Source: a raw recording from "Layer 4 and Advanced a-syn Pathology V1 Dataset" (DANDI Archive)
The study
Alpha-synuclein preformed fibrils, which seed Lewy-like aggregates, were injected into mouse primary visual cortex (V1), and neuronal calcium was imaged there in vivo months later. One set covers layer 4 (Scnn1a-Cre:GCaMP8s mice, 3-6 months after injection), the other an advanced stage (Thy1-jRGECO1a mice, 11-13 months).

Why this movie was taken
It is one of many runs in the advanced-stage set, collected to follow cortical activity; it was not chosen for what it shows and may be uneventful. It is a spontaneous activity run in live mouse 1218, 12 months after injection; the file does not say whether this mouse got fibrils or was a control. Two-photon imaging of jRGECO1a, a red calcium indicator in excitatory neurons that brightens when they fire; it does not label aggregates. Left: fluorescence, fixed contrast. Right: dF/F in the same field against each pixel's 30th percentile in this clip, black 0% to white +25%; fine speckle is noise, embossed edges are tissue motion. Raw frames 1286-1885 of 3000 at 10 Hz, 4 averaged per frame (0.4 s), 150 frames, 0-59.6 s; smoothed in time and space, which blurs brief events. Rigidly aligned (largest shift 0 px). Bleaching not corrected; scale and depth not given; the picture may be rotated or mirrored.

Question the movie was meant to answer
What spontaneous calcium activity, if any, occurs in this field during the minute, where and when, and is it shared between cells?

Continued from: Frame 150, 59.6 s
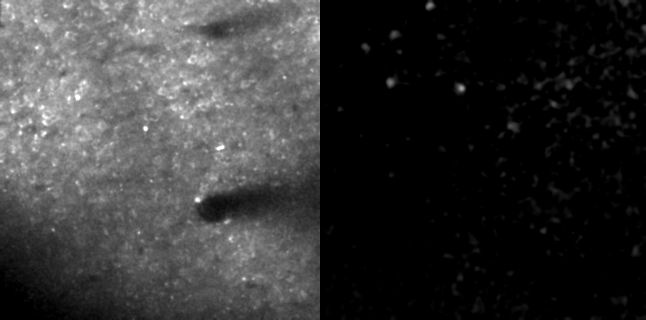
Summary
Excitatory neurons in this V1 field fire sparsely in short bursts. Spikes admit calcium, jRGECO1a brightens, and the signal falls as calcium is cleared, stretched here to about a second by smoothing. At 0.0 s only a few somata are modestly raised. Neuropil rises of about 3-9% then recur across the field, at about 2.4, 4.8-8, 10, 12-13, 15.5, 20.4, 31, 34, 37-39, 41, 48.4, 54.4, 56 and 58.4 s, separated by low states such as 11.2, 32.8 and 55.2 s. Many have a regional focus that moves: from the lower far field at 5.2 s to the upper cell-rich side at 7.6 s, mostly upper cell-rich at 20.4 s, mostly beyond the lower vessel at 38.8 s. In each rise only a few neurons stand out. The set changes, but some cells return together. Some start while neuropil is low (11.6, 55.6 s), others outlast it (13.6, 59.6 s), and a few stay active for seconds (12.8-18.4, 40.4-44.0, 42.4-46.4 s), probably through repeated bursts.

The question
The movie answers this largely. Soma-sized transients occur throughout the minute across the field. Activity is partly shared in two ways. First, more cells are active when the neuropil is high: about 12 of 160 measured cell-sized regions in its top third of frames against 7 in its bottom third, beyond time-shifted controls, with cell numbers peaking together with the neuropil or up to 0.4 s after it. Second, distant cells share timing: after local background subtraction, 124 pairs correlate above 0.5 against 15-33 expected from shifted traces, and pair correlations in the first half of the clip predict, weakly, those in the second. The field-wide signal is probably mostly neural. It is regional and moving, and when it rises the fixed bright structure gains only about a third as much (the brightest small spots about a tenth), whereas a change in excitation would scale both equally. In-plane movement is below half a pixel. Elsewhere neuropil calcium follows the local field potential in anaesthetised Thy1-GCaMP6f mice [PMC9950142] and is coherent over at least 200 µm in V1 [PMC5519560]. A small optical share is not excluded. Nothing here bears on synuclein, since treatment is unknown and aggregates are unlabelled.

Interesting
1. A small group recurs: two lower fringe cells, the lower cell of the touching pair and a cell below the lower vessel. At least three of these four are active together at 2.4-3.6, 10.4-10.8, 13.2-13.6 and 29.2-29.6 s, although they lie far apart. Four such meetings are rare in time-shifted controls (p about 0.0006), but I chose the cells after seeing them. Confidence is moderate that they share drive and low that they are connected. The rest of the 3000-frame run would test it; ensembles of this kind are known in awake mouse visual cortex [PMC8376248].

2. Neighbouring neurons sometimes brighten together but decay or re-fire separately (2.4-5.6 s, 28.8 s). One cell-rich pair joins at 38.0-38.4 s and again at 54.4 s, and then only its lower cell re-fires at 56.0 s. Confidence is moderate for separate dynamics and low for shared input. Local background subtraction hides short-range correlation, so my measurement says nothing about neighbours; paired recordings could.

3. Several compact, solid spots stay bright in fluorescence without firing. The two most conspicuous, near and between the vessels, never exceed 10% dF/F and rise less than the neuropil around them. They may be indicator stored in lysosomes, as shown for jRGECO1a [PMC4846379], or lipofuscin in an old brain. Confidence is high that they show no transients and low on identity. Spectral imaging and LAMP1 staining would help.

